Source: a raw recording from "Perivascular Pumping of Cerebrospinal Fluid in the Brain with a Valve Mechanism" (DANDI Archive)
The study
The authors used two-photon microscopy in living mice to image penetrating branches of the middle cerebral artery at two depths (0 and 100 µm), stimulating the whiskers with air puffs to study functional hyperemia, the blood-flow response to neural activity. The wider question is how arterial wall motion could move cerebrospinal fluid along the spaces around these vessels.

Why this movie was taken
It is one of many recordings across mice and depths, not chosen for what it shows. The mouse is a C57BL/6JRj male, 104 days old. Depth is 100 µm according to the session name (a stock description in the file says 0 µm). FITC dye in the blood makes vessel lumens bright, so their width reports diameter; vessel walls and surrounding fluid are not labelled. In the single grayscale panel, the round profile near the centre is the penetrating artery in cross-section; other vessels lie around it. Protocol timing: baseline 0 to 30 s, air puffs 30 to 60 s, no stimulus 60 to 91 s. Each of 180 frames averages 30 raw frames (about 0.5 s), so heartbeat pulsation is not resolved. Contrast is fixed; motion and bleaching are uncorrected. Comb-like edges are a scan artefact. Scale is not recorded; orientation may be rotated or mirrored.

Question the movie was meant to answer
Does the artery's lumen diameter change at this depth around whisker stimulation, and if so, when and by how much?

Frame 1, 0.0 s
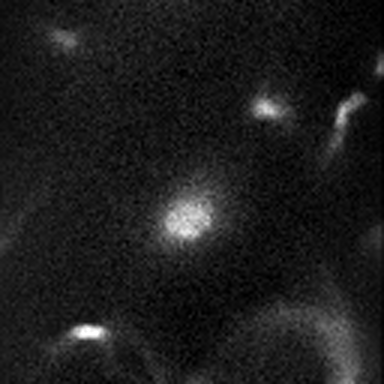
The penetrating artery carries blood from the pial surface down into the cortex, so this plane cuts across it. FITC in the plasma fills its lumen, a compact, slightly oval profile with a soft skirt on one side, probably where the vessel runs obliquely above or below focus. Around that lumen, unlabelled and invisible here, lie endothelium, a ring of smooth muscle, a thin fluid-filled perivascular space and astrocyte endfeet. The muscle's tone sets the diameter and so much of the flow resistance. In other work, active neurons and neighbouring cells send signals such as potassium, nitric oxide and prostaglandins, and endothelium helps spread hyperpolarization along the wall; the muscle relaxes and the artery widens within seconds. Air puffs starting at 30 s will test whether that happens here; any outward wall movement could squeeze perivascular fluid.

The system is now in unstimulated baseline, with the artery open and perfused. A thin, kinked vessel nearby, of capillary calibre, and several short profiles also contain dye, so the surrounding bed is perfused too; the broad, dim arc is probably a larger vessel out of focus. One frame cannot show how stable the resting tone is, and it averages over heartbeats.

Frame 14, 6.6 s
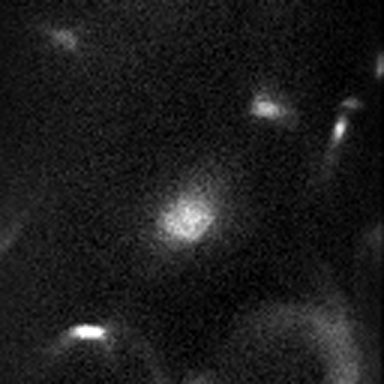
The penetrating artery holds its resting tone, with its lumen edge varying no more than between neighbouring frames, while blood in the thin, kinked capillary rearranges. For about 3 s its plasma column keeps nearly the same shape, ending just past the bend. By 4.6 s labelled plasma continues up to the neighbouring segment, and by 6.6 s the column is broken by a dark gap at the bend, with a short, bright plasma pocket below it.

Blood cells exclude FITC, so the dark stretches are probably cells filling this narrow lumen. Quickly passing cells would blur together in a half-second average; a pattern lasting seconds suggests slow or briefly stalled flow, then cells shifting position. A white cell or red-cell cluster could do this, but cell type and flow direction cannot be read. A focus shift is less likely because nearby vessels barely change. I earlier took dye here as evidence of perfusion, but it shows plasma access, not steady flow.

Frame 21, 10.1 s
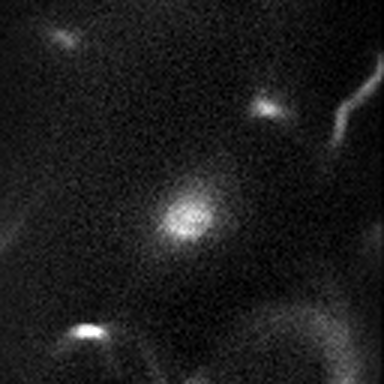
The capillary has probably returned to flowing blood, while the penetrating artery keeps its resting calibre. The dark gap at the bend fills quickly: dim plasma signal spans it by 7.1 s, and by 7.6 s one continuous column runs through both limbs. The bright pocket below the bend fades as this happens.

That pairing fits a blockage clearing. A stationary plasma pocket without cells shines at full dye brightness, whereas red cells and plasma streaming past together average to an even, intermediate signal within half a second, as seen at most times from 7.6 to 10.1 s. The stretch below the bend brightens briefly at 9.6 s, perhaps a plasma-rich interval between cells, so the supply of cells is still uneven. Flow speed and direction remain unreadable.

With no matching change in the artery's lumen and no air puff yet, the cause is more likely local, such as a cell squeezing through, than altered arterial tone. This supports the earlier reading of a brief stall.

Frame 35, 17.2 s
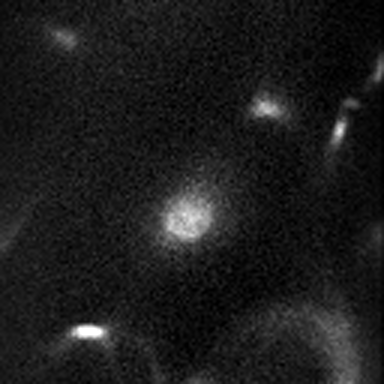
The capillary has fallen back into stop-and-go flow, while the penetrating artery keeps its resting calibre. By 11.1 s its continuous column has broken into plasma pockets separated by dark stretches, probably blood cells. The pockets hold nearly still from 11.7 to 12.7 s, shift toward the neighbouring segment by 13.7 s, then look almost unchanged until 15.2 s, as expected if the cells are nearly stationary. By 16.2 s the dark stretch has moved farther toward the neighbouring segment and a bright pocket sits below the bend. At 16.7 s a continuous column passes through both limbs for a single half-second, and by 17.2 s dark stretches have broken it again, so the pockets before and after need not be the same plasma.

The earlier refilling was therefore a short spell of passage, not lasting recovery. Repeated interruption suggests a persistent local hindrance, such as a sticky white cell or a narrow point, or low driving pressure along this branch; neither is visible. The slow shifts here run away from the lower limb, but half-second averages cannot show what happens during the quick release. Neighbouring vessels stay steady, which argues against a focus shift. Because this happens before any puff, it is spontaneous capillary behaviour, not functional hyperemia.

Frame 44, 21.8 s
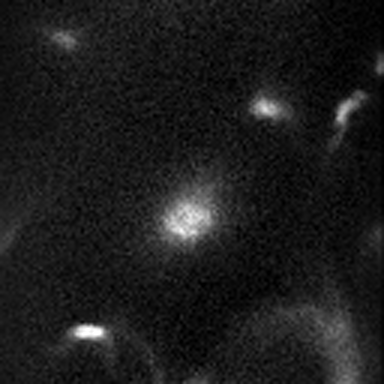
The capillary goes through another brief spell of passage and then stalls again, while the penetrating artery keeps its resting calibre. By 18.2 s labelled plasma bridges the dark stretches through both limbs. The lower limb is still brightest, then evens out and dims by 19.3 to 20.3 s, as expected when streaming red cells dilute the plasma signal. By 21.3 s the column breaks again, leaving plasma at the bend cut off from the neighbouring segment, and the gap persists at 21.8 s.

The gap reappears in roughly the stretch that was dark at 17.2 s and in the opening seconds, just past the bend. This favours a fixed local hindrance, such as a narrow point or an adherent white cell, though low driving pressure remains possible. Between 21.3 and 21.8 s the plasma at the bend shifts slightly toward the neighbouring segment, the same direction as the slow shifts before it; that is too small a movement to establish net flow.

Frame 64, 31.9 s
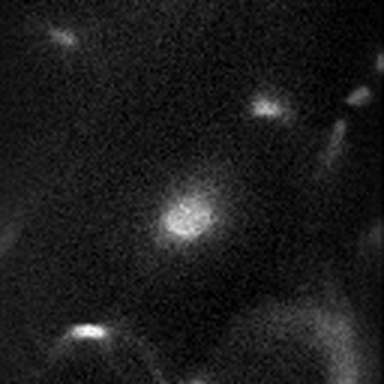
The capillary first goes through its longest stall yet, then its blood cells shift about 1.5 s into the air puffs. From 21.8 to about 29 s its plasma column barely changes, including the gap before the neighbouring segment; around 30 s the gap only rocks slightly in place. At 31.4 s the column has suddenly rearranged, with dim plasma reaching from the neighbouring segment to the bend. By 31.9 s the once-bright bend is dark, probably filled by blood cells, with a plasma pocket on the far side and dimmer plasma reaching farther down the lower limb.

Rising inflow pressure or a slight deformation as the mouse moves could dislodge stalled cells. Yet similar rearrangements occurred before any puff, so the timing may be coincidence. A dark stretch at the bend as well as beyond it also weakens the single fixed obstruction I favoured; the cell train itself may jam.

The penetrating artery holds its tone through the rest of baseline. Its lumen at 31.9 s is within frame-to-frame variation, so dilation has not begun and cannot explain this first shift, although vessels upstream are out of view.

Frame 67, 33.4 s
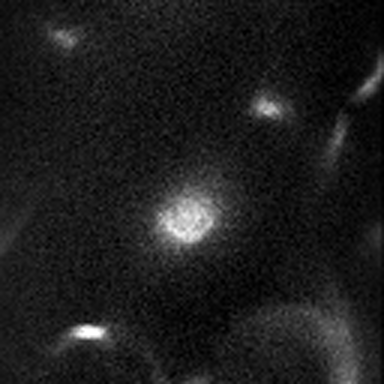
The penetrating artery is beginning to relax and widen, about 3 s into the air puffs. Its lumen edge stays within earlier variation through 32.4 s, lies about 6 percent outside the resting calibre at 32.9 s, and by 33.4 s has moved outward on most sides, roughly 15 percent wider than at rest. The short bright vessel nearby keeps its size, which argues against a general focus or brightness change. The delay suits smooth muscle relaxing to neurovascular signals, but one or two frames cannot prove a sustained dilation.

The capillary's blood column now creeps steadily. The plasma pocket beyond the bend moves away from the lower limb at each step from 31.9 to 32.9 s, and plasma joins the neighbouring segment by 33.4 s; the dark cell gap and lower plasma follow. This moving gap indicates a sliding cell train rather than a fixed plug there. Because the train first shifted before clear widening, dilation of this stretch of artery may not have started it.

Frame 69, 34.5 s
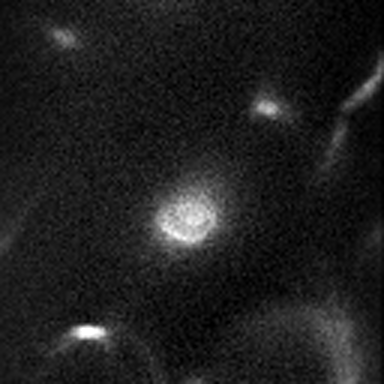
The penetrating artery keeps widening about 4.5 s into the puffs, so the tentative dilation now looks real. Its lumen edge moves outward at both 34.0 and 34.5 s, in nearly every direction and least over part of the side with the soft skirt, bringing the lumen to about a quarter wider than its resting calibre. The short bright vessel shifts slightly but keeps its size, which argues against a general focus change. Smooth muscle is probably still relaxing under neurovascular signals; the wall should press on the surrounding fluid space, but neither is labelled. The plasma signal is strongest along one edge at 34.5 s, possibly a cell-poor layer beside the wall.

The capillary's blood column reverses. Plasma from the neighbouring segment extends back toward the bend, the dark gap shifts toward the lower limb, and the plasma there dims and reaches farther down. The opposite creep I described at 33.4 s was therefore not sustained net flow. Changing pressure as upstream vessels dilate could cause this, but cells in the capillary also shifted before the puffs.

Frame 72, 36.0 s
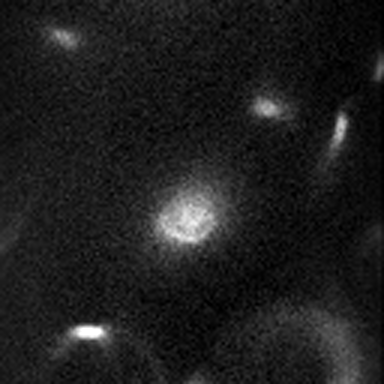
The penetrating artery reaches its widest and is already beginning to narrow again, only 5 to 6 s into the puffs. The lumen peaks at 34.5 to 35.0 s, about a quarter wider than at rest, and by 36.0 s has slipped to roughly a fifth wider, a small step but in the same direction at both 35.5 and 36.0 s. Smooth muscle tone is probably starting to return although the puffs continue, as if the dilating signals were strongest at stimulus onset; two or three frames cannot yet separate this from a wavering peak. The strong plasma signal along one edge persists, consistent with the cell-poor layer suggested earlier.

The capillary's blood column reverses again, so the movement toward the lower limb at 34.5 s was brief. Plasma beyond the bend withdraws at each step toward the neighbouring segment, leaving a lengthening dark stretch, while plasma just below the bend stays nearly in place and brightens. Blood cells may be leaving the lower limb to join the train at the bend, leaving cell-poor plasma behind. Arterial widening has stopped by now, so it does not obviously drive this shift.

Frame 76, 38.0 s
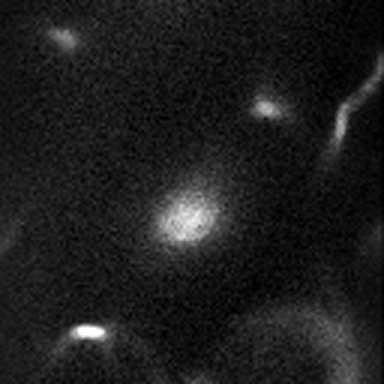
The capillary switches abruptly from creeping to probable through-flow, while the penetrating artery clearly regains tone only 8 s into the puffs. The dark gap beyond the bend is gone within one half-second frame, at 36.5 s, and plasma signal stays continuous through both limbs to 38.0 s. The upper limb has an even, intermediate signal, as expected when red cells and plasma stream past together. The bright plasma below the bend dims more gradually, suggesting that cells are mixing back into the cell-poor stretch.

The still wider artery may have raised the pressure driving this branch, but similar spells occurred before any puff. Flow outlasting those 2 to 3 s spells would make a link more convincing.

The artery's lumen falls from about a fifth above its resting calibre at 36.0 s to about a tenth above it at 38.0 s, so roughly half the dilation is gone while the puffs go on. Fading neural drive or active reconstriction could explain this; neither is labelled. Its bright rim fades into an even lumen signal from 36.5 s, so the cell-poor wall layer I suggested was at best transient.

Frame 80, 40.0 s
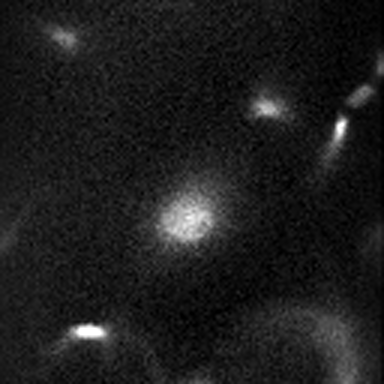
The capillary loses its through-flow after about 2 s and returns to a stall, while the penetrating artery keeps narrowing. By 38.5 s dark stretches, probably blood cells, break the column beyond the bend. Between 39.0 and 39.5 s the nearer gap moves into the bend, the plasma pocket beyond it lengthens, and plasma just below it brightens, suggesting that the cell train slips slightly toward the lower limb. By 40.0 s the pockets have almost the same outlines, as expected of nearly stationary cells. The bright plasma below the bend is probably cell-poor, while the dimmer pocket beyond may still contain cells or lie slightly off focus.

This spell lasted no longer than those before the puffs, which weakens the idea that arterial dilation drove it. Local jamming or low driving pressure still fits, now with cells held at two places.

Ten seconds into the puffs the artery's lumen is only about 5 to 9 percent wider than at rest, so its smooth muscle has regained most of its tone with the stimulus still running.

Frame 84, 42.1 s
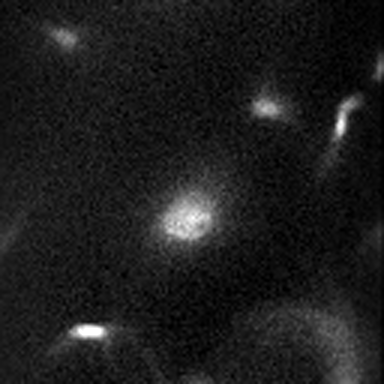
The capillary goes through another brief spell of probable through-flow and then jams again, while the penetrating artery is almost back to its resting calibre 12 s into the puffs. By 40.5 s the gap at the bend has filled with plasma, and by 41.1 s a continuous column reaches the neighbouring segment. Both limbs dim by 41.6 s, consistent with red cells streaming through and diluting the plasma signal. At 42.1 s a dark stretch again separates the bend from the neighbouring segment, and plasma below the bend brightens, as if fewer cells were entering it.

The stall I described at 40.0 s was therefore only a short pause. The gap returns to a stretch that was also dark during baseline, which partly revives the idea of a narrow point where successive cells lodge, rather than one permanently stuck cell.

The artery's lumen is now only about 2 to 6 percent wider than at rest. Its smooth muscle tone is recovering smoothly through the capillary's stop and start, so the two show no obvious step-by-step link.

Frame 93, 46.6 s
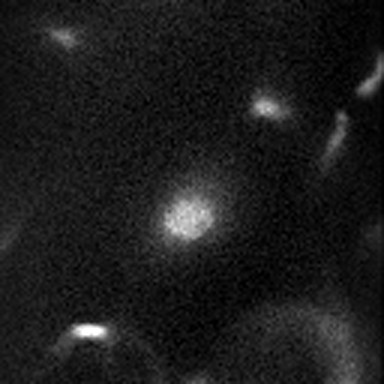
The capillary reconnects for about 3 s and then jams again, while the penetrating artery returns to its resting calibre about 15 s into the puffs. Plasma still stops just past the bend at 42.6 s, but by 43.1 s it joins the neighbouring segment, and the column stays continuous to 46.1 s. The upper limb has the intermediate signal of mixed cells and plasma, yet the pocket below the bend stays bright until 45.6 s. Few red cells are probably entering that stretch, so continuity here may mean slow or plasma-rich flow rather than brisk passage. At 46.1 s this pocket also dims, as if red cells were arriving at last.

By 46.6 s the bend is dark and the lower limb stays dim, as if a group of blood cells had moved into both. This gap includes the bend itself, which again weakens the single narrow point I revived at 42.1 s; a shifting cell train fits better.

The artery's lumen loses its last few percent of widening by about 45 s, so its dilation has ended well before the puffs do, and this jam forms at resting calibre.

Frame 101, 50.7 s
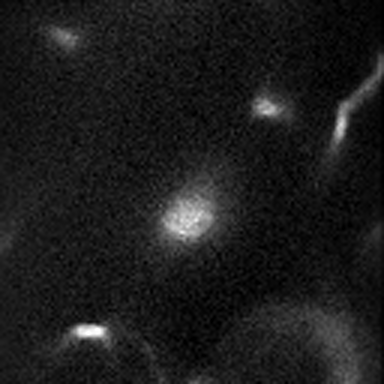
The capillary's jammed cell train loosens over about 4 s and then gives way, while the penetrating artery stays at its resting calibre almost 21 s into the puffs. From 46.6 to 48.7 s the dark gap between the bend and the neighbouring segment persists. A small hook of plasma near the bend, with a dark notch beside it by 48.1 s, may be plasma curving around a blood cell. By 49.2 s this hook has shifted toward the neighbouring segment, where the plasma has withdrawn and dimmed, so the train is probably sliding away from the lower limb. Dim plasma bridges the gap by 50.2 s, and the column is continuous by 50.7 s.

The same creep preceded the release at 36.5 s, but the train slipped the other way before the one at 40.5 s, so net flow direction remains unsettled. Plasma below the bend brightens until 50.2 s, suggesting that few cells are replacing those that leave.

The artery's lumen varies only within frame-to-frame noise around its resting calibre, so this release needs no dilation of this artery. Continued puffing has brought no second widening so far.

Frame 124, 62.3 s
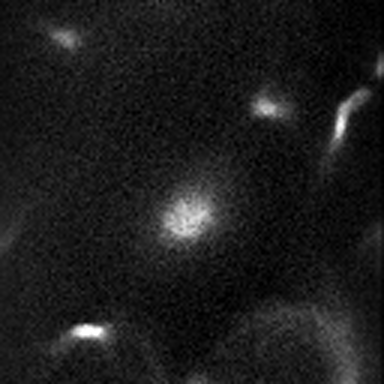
The capillary's passage at 50.7 s gives way to a long stall that outlasts the air puffs, while the penetrating artery stays at, or a few percent below, its resting calibre. The column is still joined at 51.2 s, but by 51.7 s a dark stretch, probably blood cells, lies just past the bend and the lower limb is dim. From there to about 54 s the gap moves step by step toward the neighbouring segment and bright plasma fills the bend, consistent with the train sliding away from the lower limb. The pockets then keep almost the same outlines through 62.3 s, apart from slight narrowing of the gap around 59 to 60 s, perhaps cells rocking in place; no half-second frame shows a passage.

This stall approaches the longest one in baseline and, like it, forms with the artery near resting calibre, so local jamming or low driving pressure remains likely.

The end of the puffs brings no change in the artery, whose dilation was already over. Its lumen runs about 3 percent narrower than in baseline, a difference small enough to come from slight tissue drift as well as from extra muscle tone.

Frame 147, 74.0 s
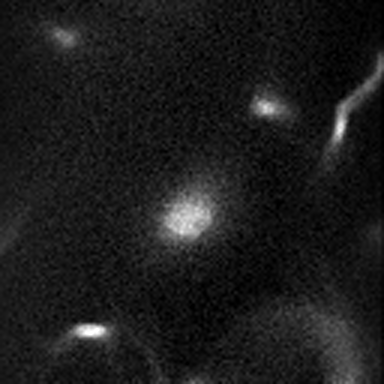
The capillary stays jammed until 72.5 s, then reconnects within half a second, at 73.0 s, 13 s after the puffs ended. From 62.3 to 72.5 s its plasma pockets and the cell gap before the neighbouring segment keep nearly the same outlines. With the unchanged pattern since about 54.7 s, this is the longest stall so far, close to 18 s. From 73.0 s a continuous column of intermediate signal replaces the gap, suggesting mixed cells and plasma passing. The pocket below the bend remains bright, so few red cells are probably entering it. The train shows no creep before release, unlike at 36.5 and 50.7 s, so the blockage here gave way all at once.

The penetrating artery's lumen stays about 3 to 4 percent below its baseline calibre, with no step at the release, so no change in this artery accounts for it. In other work arteries that dilate through a long stimulus narrow after it ends; here there was no dilation left to lose. The slightly small lumen could be a mild overshoot of tone, but slight tissue drift could do the same.

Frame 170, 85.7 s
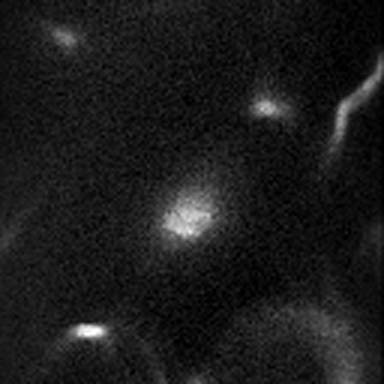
The capillary now passes blood most of the time, broken only by two brief gaps, while the penetrating artery stays at or just below its resting calibre almost 26 s after the puffs. Its column stays continuous from 74.0 to 77.5 s. At 78.0 s a dark stretch, probably one or a few blood cells, lies near the neighbouring segment, but half a second later the column is joined again. Around 79.6 to 80.1 s a separate gap appears just past the bend, and by 80.6 s plasma reconnects both limbs. Because flow rejoined in between, these are probably different cells slipping through rather than one train moving back. The pocket below the bend is bright at most times until 85.1 s, then dims at 85.7 s to the upper limb's intermediate signal, suggesting that red cells have entered that cell-poor stretch.

The artery's lumen stays a few percent below baseline with no step at either gap. The capillary's better passage therefore needs no arterial widening, and points to something easing within the branch itself or in vessels out of view.

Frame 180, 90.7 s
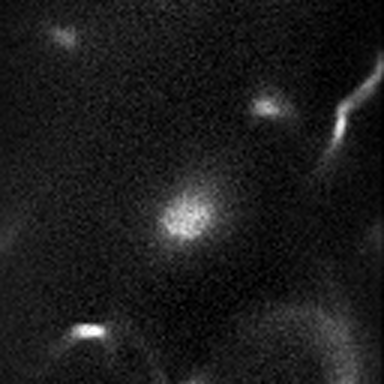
The capillary keeps its column continuous to the end of the recording, while the penetrating artery ends close to its resting calibre 30 s after the puffs. In every half-second frame since 80.6 s the two limbs stay joined, about 10 s and the longest connected spell so far. Plasma below the bend brightens again by 86.2 s and stays bright, while the upper limb keeps its intermediate signal. The dimming at 85.7 s was therefore a brief passage of red cells, and this stretch probably remains cell-poor, with slow or plasma-rich flow. The artery was at about the same calibre during the long stall around stimulus end, so its calibre does not explain this spell.

The artery's lumen edges out by about 3 percent near 88 s, back to its baseline value. Over the whole recording it widened by about a quarter 3 to 5 s into the puffs, had lost half of that by about 38 s and all of it by about 45 s, and did not widen again. The onset suits functional hyperemia, and the recovery argues against a lasting shift of the imaging plane; spontaneous tone change remains possible from one trial.

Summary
The penetrating artery delivers blood into the cortex, and its smooth muscle tone sets its lumen diameter. FITC labels only plasma, so muscle, signalling and perivascular fluid are inferred. The lumen kept a steady resting calibre through baseline, began widening at 32.9 s, about 3 s into the puffs, and peaked at 34.5 to 35.0 s, about a quarter wider, probably as its muscle relaxed.

There was no plateau. The lumen narrowed from about 35.5 s, had lost half its widening by 37 to 38 s and was back at resting calibre by about 45 s, 15 s before the puffs ended. It then ran roughly 3 to 4 percent below baseline, returning to it near 88 s; tissue drift could account for so small a difference.

The nearby capillary alternated between stalls and brief passage throughout. Long stalls ran from 21.3 to about 31 s, mostly in baseline, and from about 54.7 to 72.5 s, across stimulus end. Slow shifts of its cell train mostly ran away from the lower limb, with a brief reversal at 34.0 to 34.5 s. From 73.0 s it passed blood most of the time, and from 80.6 s without a break.

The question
Yes for this trial. The lumen widened once, early in whisker stimulation: onset 32.9 s, peak 34.5 to 35.0 s, 23 to 27 percent in diameter depending on how the edge is defined, against about 2 percent frame-to-frame noise. By 38.0 s it was 8 to 14 percent above rest and by 45 s not measurably different. Nothing further happened during the rest of the puffs or at their end. The edge moved outward in nearly every direction while the short bright vessel kept its size, so a general focus change is unlikely, though another small vessel dimmed and slight tissue movement cannot be excluded. A second recording of the same artery at this depth shows the same time course, peaking near 35 s at 23 to 31 percent, and first peaks near 34 to 34.5 s also occur in this mouse's upper plane and in another mouse. This timing makes a chance spontaneous dilation unlikely. A startle or movement response to the puffs is not excluded, and the recorded depth is ambiguous.

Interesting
1. The artery gave only an early, transient dilation to a 30 s stimulus. In awake mice, arterioles peaked within 5 s and then widened further if puffs continued, and blocking NMDA receptors removed the late part; neuronal calcium itself declined during the stimulus [PMC9780254]. Here the late part is missing, perhaps because neurons adapted, astrocyte signals were weak, or the response was mainly arousal. I am sure of the narrowing, unsure of the cause. Neuronal and astrocyte calcium imaging with pupil and movement tracking would separate these.

2. The capillary stalled repeatedly, before, during and after the puffs. In the second recording of this field the same stretch past the bend stayed dark almost throughout, with brief bridging near 16, 33 to 34.5 and 75 to 76 s. That favours a persistent local hindrance, such as a narrow point or a sticky white cell, over chance jams, with low driving pressure still possible. In both recordings cells shifted within 1.5 to 3 s of puff onset, so stimulation may nudge them, but spontaneous shifts are as large. Fast line scans with labelled white cells and red cells would test this.

3. Plasma below the bend often stayed bright while the upper limb was intermediate, as at 50.7 and 90.7 s. Few red cells may enter this stretch, perhaps because a hidden branch diverts them. I am only moderately sure, since vessel depth also affects brightness. A z-stack plus red-cell counts in both limbs would separate these.

